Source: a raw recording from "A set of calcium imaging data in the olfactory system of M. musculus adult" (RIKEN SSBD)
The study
In vivo two-photon GCaMP imaging of sensory neuron cell bodies, their axon terminals in olfactory bulb glomeruli, and mitral/tufted cells, comparing activity during nasal airflow (natural breathing, artificial sniffing or continuous flow) and during odors at several dilutions.

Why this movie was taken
One of many odor recordings. A living, tracheotomized mouse gets butyric acid 1:100 (inferred from the label) for 12 s under artificial sniffing, one cycle per 0.6 s (inferred). GCaMP3 (brighter when calcium rises) is in mitral/tufted cells, inferred to be dendrites in glomeruli. Stimulus times were not recorded; onset at about 55 s is inferred from other trials, so the end would be near 67 s. Both panels show the same 489 x 24 µm strip, 0.66 µm per pixel. Top: fluorescence, fixed contrast. Bottom: dF/F against the 48-53 s mean; black no change, red +30%, yellow +80%, white +150% or more, blue -25%, cyan -50%. 255 frames, 0.110 s apart, each the mean of 3 scans, cover 48.0-75.9 s of an 81 s recording. No motion or bleaching correction; detector offset not subtracted, so dF/F size is approximate.

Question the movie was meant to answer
Does mitral/tufted cell calcium change around the odor exposure, and if so where, when, in which direction, and in time with the sniff cycle or not?

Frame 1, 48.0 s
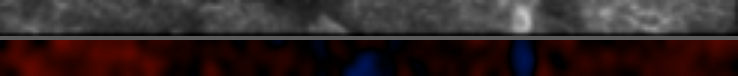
Mitral and tufted cells, the output neurons of the olfactory bulb, are being filmed through what are probably their dendritic tufts in glomeruli. In the bulb generally, sensory neurons expressing the same odorant receptor converge on one glomerulus and release glutamate onto these tufts, while periglomerular and short-axon cells inhibit them. Excitation opens NMDA receptors and voltage-gated calcium channels, so GCaMP3 brightens; inhibition of ongoing firing can dim it. Airflow alone can drive sensory neurons, partly mechanically, so artificial sniffing may impose a rhythm before any odor. Butyric acid will test which glomeruli add excitation, lose activity or stay indifferent.

For now the cells are in their pre-odor state, about 7 s before the inferred onset. Finely textured neuropil forms several patches, likely glomeruli, separated by darker gaps that may hold vessels or juxtaglomerular cell bodies; one compact, much brighter profile could be a tufted cell body or thick dendrite. GCaMP3 sits slightly above its baseline mean across one end patch and nearer the mean in most others, which fits modest ongoing or sniff-driven activity, though one frame cannot show a rhythm. It is below the mean at the bright profile and at one dark gap, where slight tissue movement could mimic lower calcium.

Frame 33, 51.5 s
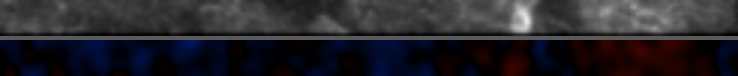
Mitral and tufted dendrites follow a sniff-paced calcium rhythm before any odor. GCaMP3 rises and falls together in all neuropil patches about every 0.6 s, with peaks near 49.2, 49.8, 50.5 and 51.1 s. Each swing is small, roughly 2-7% either side of the running level; the largest, at 49.2 s, lifts the patches by about 5-10% and is gone within 0.3 s. The period matches the artificial sniff cycle, so airflow probably drives each volley; in other mice, rhythmic air movement without odor is thought to entrain sensory neurons, partly through mechanosensation [PMC7378796]. Movement is a poorer explanation, because bright and dim structures brighten together and hold their place.

Glomeruli share this timing but not its strength. The bright profile and the end patch beyond the neighbouring dark gap swing most, and the inner part of the opposite half least. A bright wedge beside the mid-strip gap hardly takes part, so it may not be an active mitral or tufted process. The bright profile also climbs slowly, from about 8% below its mean to slightly above, so its firing may drift separately. Odor responses must stand out from this rhythm.

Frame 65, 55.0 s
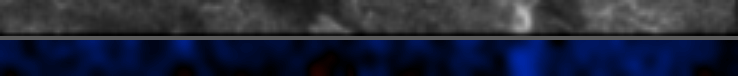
Mitral and tufted cells keep their sniff-paced rhythm while their average calcium settles to a quieter level, still before the inferred odor onset. Shared GCaMP3 peaks continue about 0.6 s apart, for example near 52.2, 52.8, 53.4 and 54.6 s. At 52.8 s the volley reaches about 10% at the bright profile and in the end patch beside it, while the opposite half barely leaves its mean. From 53.7 s the rhythm rides on a lower level, with the end patch about 12% below its mean in the trough at 54.4 s.

The bright profile drifts apart from the neuropil. It averages about 5-7% above its mean until 53.5 s, then drops to about 14% below by 55.0 s, the deepest fall in the strip. It keeps its place and its bright rim around a dimmer centre, which suits a tufted cell body with GCaMP3 excluded from the nucleus, so its dimming is probably lower firing and calcium clearance, though a focus shift remains possible.

Because sniff-timed volleys persist through the lull, airflow-driven input has probably weakened or met more inhibition rather than stopped. Odor-evoked inhibition is unlikely unless the odor arrived earlier than inferred.

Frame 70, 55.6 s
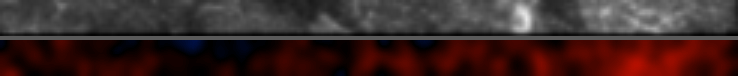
Mitral and tufted dendrites leave the lull abruptly, with calcium rising in much of the strip within about 0.1 s. After one more small sniff peak near 55.25 s and a trough at 55.5 s, GCaMP3 rises above its mean in most patches by 55.6 s. The end glomerular patch beyond the dark gap next to the bright profile leads at about 15%, more than 20% at its centre. The middle patch and the profile reach about 7%, and the opposite half rises weakly and unevenly.

The rise starts where the sniff rhythm was due to swing upward, so it probably follows a fresh inflow of air into the nose. Such speed suits a synchronized burst of sensory input, with glutamate release opening calcium entry in many tufts at once. The graded response suggests that the end patch receives earlier or stronger drive, or less inhibition.

The timing fits butyric acid's inferred arrival, but the rise is only a little larger than the strongest airflow volleys, which reached about 10%. Persistence or growth with later sniffs would favor odor.

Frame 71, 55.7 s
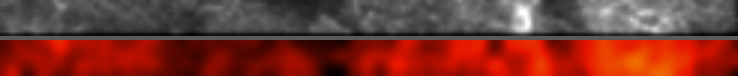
Mitral and tufted cells are still gaining calcium, and the rise now far exceeds the pre-odor sniff volleys, so it is more likely to be the first butyric acid response. In 0.11 s the end glomerular patch climbs from about 15% to about 40% above baseline, near 50% at its centre. The middle patch and the bright profile, barely raised one frame ago, reach about 25-30%. The opposite half rises to about 15-20%. The bright wedge beside the mid-strip gap stays close to baseline, which argues against a uniform brightness change.

The same ranking of patches persists as the signal grows, which suggests that one volley of sensory input reaches many glomeruli with unequal timing or strength. GCaMP3 reports calcium with a lag, so part of this climb may be indicator catching up. The probable tufted cell brightens along its rim, consistent with spikes carrying calcium entry into the soma, and it trails the end patch by less than about a frame. An unusually strong airflow-driven burst is still possible until later sniffs are seen.

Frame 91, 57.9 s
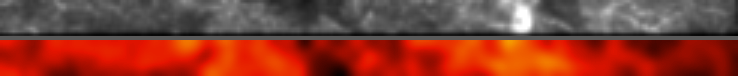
Mitral and tufted cells hold raised calcium across several sniffs, and the response is paced by them, making butyric acid more likely than one strong airflow burst. GCaMP3 peaks near 55.85, 56.45, 57.0 and 57.65 s, continuing the pre-odor 0.6 s rhythm in step. At the 56.5 s maximum the probable tufted cell body reaches about 75%, the end patch about 60%, and the middle patch and opposite half about 45-50%. Incomplete troughs between peaks suit repeated receptor volleys with slow calcium clearance and indicator decay.

The opposite half catches up by 56.0 s, so the early order reflected timing as well as strength. The ranking then shifts: the end patch's peaks shrink from about 60% to just under 40% by 57.65 s, while the opposite half still reaches 40-48%. In the trough at 57.9 s the end patch is near 20%, the opposite half about 30-35% and the cell body about 45%. Receptor adaptation or growing local inhibition could curtail the end patch's drive; its ring-like detail also softens, so a focus shift may contribute. The bright wedge beside the mid-strip gap rises by less than 20%, partly through light from its neighbours.

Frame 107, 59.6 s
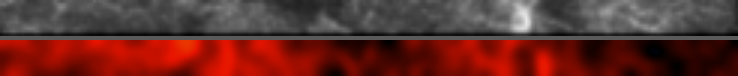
Mitral and tufted cells keep their sniff-paced rise and fall on a shrinking calcium response. GCaMP3 peaks across all patches near 58.25, 58.9 and 59.45 s, each lower than the last in most of the strip, with troughs between. The 0.6 s spacing continues the earlier rhythm in step, so these are probably receptor volleys set by artificial sniffing. Breathing movement is a less likely cause, because the tracheotomized animal's own breathing bypasses the nose and would have to match the sniff cycle.

The end patch rebounds to about 33% at 58.25 s, so its low level at 57.9 s was partly a sniff trough. Its later volleys reach only about 20%, and by 59.6 s it is near baseline, while the opposite half keeps about 20-25%. The probable tufted cell body still peaks near 50% at 58.9 s, then falls to about 15%, though neuropil just beside it stays higher.

If butyric acid is still flowing, as inferred, receptor adaptation, depressed transmitter release or growing inhibition probably weakens each volley, unequally among glomeruli. In other mouse recordings, glutamate input to these dendrites often adapts over repeated odor inhalations, and differs between glomeruli [PMC8059884].

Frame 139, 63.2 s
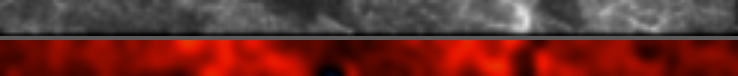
Mitral and tufted cells shift the balance of activity between glomeruli while sniff-timed volleys continue. GCaMP3 peaks about every 0.6 s, near 60.1, 60.7, 61.3, 61.9, 62.5 and 63.1 s, with swings of about 4-6% either side. Averaged over sniffs, the end patch is only about 3% above baseline around 60-61 s, dipping about 3-6% below it in the troughs at 60.9 and 61.5 s. From the 61.9 s volley it recovers, averaging about 13% after 62.4 s. The middle patch gains similarly, from about 11% to 17%. Meanwhile the outer portion of the opposite half declines from about 21% to 15%, and its inner portion holds near 20%.

The probable tufted cell body sinks to about 13% below baseline at 61.5 s, then returns to about baseline or slightly above.

Fading was therefore partly reversible in the end patch, so receptor adaptation or transmitter depression cannot be the whole explanation. Periglomerular or granule-cell inhibition may have eased, or sensory input may have strengthened for a few sniffs. A brief focus change could contribute, because fine detail softens at the dip and sharpens on recovery.

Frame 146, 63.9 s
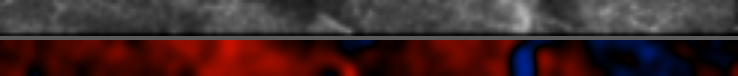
Mitral and tufted dendrites receive another sniff-timed volley, but the probable tufted cell body does not follow it. GCaMP3 sags in most patches at 63.3-63.4 s, climbs over about 0.2 s to a peak at 63.6 s, then decays by 63.9 s, one 0.6 s sniff. The opposite half's outer portion swings from about 10% to 20% and back, so its low level at the start is sniff phase, not a lasting fade.

The cell body declines through that volley, from about 10% above baseline to about 12% below, while adjacent neuropil peaks near 20%. Local inhibition may outweigh its excitation, or its firing may have lapsed; it holds position, but a slight focus shift could also dim its narrow rim, and one missed volley is little evidence. The end patch rises only weakly, then slips to about baseline, while the opposite half's inner portion keeps about 17%. The response therefore continues as unequal balances of drive, inhibition and calcium clearance.

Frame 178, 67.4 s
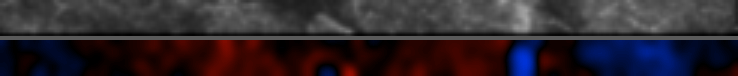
Mitral and tufted cells lose most of their remaining calcium response before butyric acid's inferred end near 67 s, yet each sniff still lifts them. Small GCaMP3 volleys peak near 64.3, 64.85, 65.45, 66.05, 66.65 and 67.25 s in all patches, with swings of about 3-5% either side. Beneath them the sniff-averaged level falls: in the end patch to about 6% below its pre-odor mean, with volleys returning it only to about baseline, and in the middle patch from about 12% to a few percent above. The opposite half's outer portion falls to about 6% and its inner portion to about 10%. The probable tufted cell body sinks to about 20% below in the troughs after 66 s, while neuropil around it stays slightly raised.

The volleys keep almost their pre-odor size, so sniff-timed input still reaches the glomeruli while sustained excitation disappears. Receptor adaptation or transmitter depression could remove the odor drive, and sustained local inhibition could lower ongoing firing. In other mouse recordings, suppressed calcium in these cells usually came with reduced glutamate input [PMC8059884], which favors weaker input, but nothing here reports transmitter. No distinct offset response is visible by 67.4 s.

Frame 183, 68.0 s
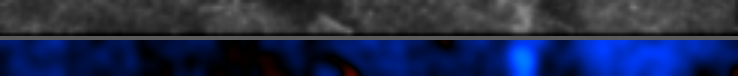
Mitral and tufted cells lose calcium together over one full sniff interval, and the volley due near 67.85 s does not appear. After the small peak near 67.25 s, GCaMP3 declines steadily. The middle patch and the opposite half's outer portion cross below their means by 67.7 s, and the inner portion keeps a slight rise until about 67.8 s. By 68.0 s most neuropil lies up to 10% below baseline, the end patch about 20% below and the probable tufted cell body about 30% below.

The two ends of this interval fall at nearly the same expected sniff phase, so an ordinary trough does not explain the net loss. It fits odor drive ending near the inferred offset, with calcium clearance and slow indicator decay exposing reduced firing. Lingering inhibition or weakened receptor responses to airflow could carry cells below baseline. Bleaching is too gradual to cause a fall within one sniff, and the bright wedge beside the mid-strip gap stays near its baseline, so a general loss of brightness is unlikely; slight tissue movement could still contribute.

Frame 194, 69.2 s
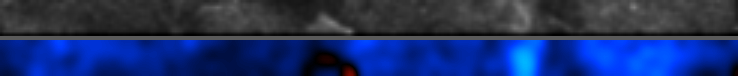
Mitral and tufted cells sink further below their pre-odor calcium level over about two expected sniffs, with no clear volley lifting them. The opposite half, the last to lose its odor-period rise, falls to about 15% below in its outer portion and about 9% below in its inner portion by 69.2 s. The middle patch drops to about 16% below. The end patch settles about 25% below, and the probable tufted cell body reaches about 35-40% below.

The fall slows but continues to about 2 s after the inferred odor end, which indicator decay alone would not be expected to carry below baseline. Ongoing firing has probably dropped, through lingering local inhibition or receptors less responsive to airflow. The sniff rhythm shrinks to about 1%, so if sniffing continues its input now evokes little visible calcium.

The bright wedge by the mid-strip gap has a dimmed core and a brightened edge, a sign of tissue displacement of about 1 µm. Its overall brightness stays within about 5% of baseline, so bleaching is unlikely to explain the larger losses around it. A change of focus could still deepen the drop, especially at the cell body, so suppression remains probable rather than proven.

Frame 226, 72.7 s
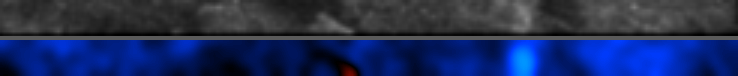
Mitral and tufted cells stop losing calcium, hold a low level and begin a slight return, with a faint sniff rhythm reappearing. Averaged over sniffs, the end patch eases from about 26% to 22% below its pre-odor mean, the middle patch from about 16% to 13%, and the probable tufted cell body from about 36% to 33%. The opposite half changes by only about 1%. On top of this, GCaMP3 lifts by 1-2% in most patches about every 0.6 s, near 70.3, 70.9, 71.4, 72.1 and 72.7 s, in step with the pre-odor rhythm. The relative brightness at 72.7 s is mostly such a peak.

The rhythm suggests that artificial sniffing never stopped and that airflow still reaches the receptors, but moves the calcium of these cells far less than before odor. Firing probably remains reduced through slow local inhibition or receptors still recovering from butyric acid. Low resting calcium may also shrink what GCaMP3 reports.

Bleaching should keep lowering the signal, so the plateau and slight recovery weigh against it as the main cause. The wedge by the mid-strip gap keeps its brightened edge, so a small lasting displacement could still hold signals low, especially at the narrow cell rim.

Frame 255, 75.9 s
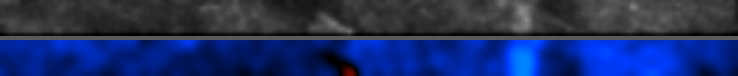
Mitral and tufted cells remain below their pre-odor calcium level to the end of the movie, about 9 s after butyric acid's inferred end, with only a partial and uneven recovery. The end patch goes on easing, from about 22% to 19-20% below, and the probable tufted cell body from about 33% to 30%. The middle patch stays near 14% below, and the opposite half near 13% in its outer portion and 8% in its inner portion. Small GCaMP3 lifts recur about every 0.6 s, near 73.3, 73.9, 74.4, 75.05 and 75.7 s. At about 2% either side they are a third to a half of their pre-odor size in the end and middle patches, and smaller still at the cell body.

Sniff-timed airflow therefore probably still drives these glomeruli, but weakly. Slow inhibition or weakened receptor input probably keeps firing low. The bright wedge beside the mid-strip gap stays within about 5% of its baseline and the end patch recovers, so bleaching cannot easily explain the loss; the lasting displacement remains a possible contributor, mainly at the cell body. The evidence is strongest for the earlier excitation: widespread, unequal between glomeruli, sniff-paced, and fading before the inferred odor end.

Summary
Mitral and tufted cells receive odor- and airflow-driven glutamate from sensory neurons in glomeruli, while local interneurons inhibit them. GCaMP3 reports the resulting calcium balance, with a lag. Before odor, calcium already rose and fell together in all patches every 0.6 s, by about 2-7%, probably driven by airflow; the mean level sagged slightly by 55.0 s. Calcium then rose abruptly at 55.6 s, on the upstroke of an expected sniff. The end glomerular patch led and the others followed within about 0.1 s. The response peaked near 56.5 s, at about 75% in the probable tufted cell body, 60% in the end patch and 45-50% elsewhere, with sniff-timed peaks throughout. It then weakened unevenly; the end patch dipped around 61 s and partly recovered by 62.5 s. The last clear volley came at 67.25 s. The next was missing, and calcium fell below the pre-odor mean by 68.0 s. It stayed low to 75.9 s, recovering slightly in the end patch, with the sniff rhythm reduced to 1-2%. Reduced firing is the probable reason.

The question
Largely answered. Calcium rises in nearly all neuropil patches from 55.6 s, unequally, to 45-75%, against pre-odor volleys of at most about 10%. The rise persists for about 12 s, and three repeat recordings of the same odor on the same strip show a similar rise and a similar fall, so butyric acid is its likely cause, although odor timing is inferred. The activity is in time with the sniff cycle: a 0.6 s rhythm runs in step before, during and after odor. Across the four recordings the onset time varies by up to 0.4 s, yet falls at nearly the same phase of the pre-odor rhythm. No sniff signal was recorded, so which part of the cycle drives each volley is unknown. The later decrease is strongest at the probable cell body (about 35%) and end patch (about 25%). Bleaching is unlikely, because a bright wedge in the strip keeps its brightness within about 5% and the end patch recovers slightly, but inhibition is not proven.

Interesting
1. The end patch leads at 55.6-55.7 s by about 0.05 s, then fades while the opposite half catches up. It also leads slightly in the repeats. Glomeruli may differ in receptor affinity, adaptation or inhibition. The order is fairly certain, its cause is not. Dilution series with presynaptic GCaMP imaging and a recorded sniff signal would test this.

2. The probable tufted cell body has the largest rise, then sinks below baseline from about 64 s while adjacent neuropil stays raised. Its firing may be inhibited separately from dendritic input, or the neuropil may belong to other cells. Confidence is moderate: the repeats also end with the body lowest, but tissue displacement of about 1 µm and focus matter. Volumetric imaging of sparsely labelled cells, with a calcium-insensitive reference dye and electrical recording, could decide.

3. After odor, the sniff rhythm almost vanishes, then returns to a third to a half of its pre-odor size in the end and middle patches, while mean calcium stays low. The repeats show the same, so odor may leave airflow responses depressed, at the receptors or through inhibition. Confidence in the change is good, in the mechanism low. Clean-air trials, longer recordings, presynaptic imaging and GABA receptor blockade would test this.

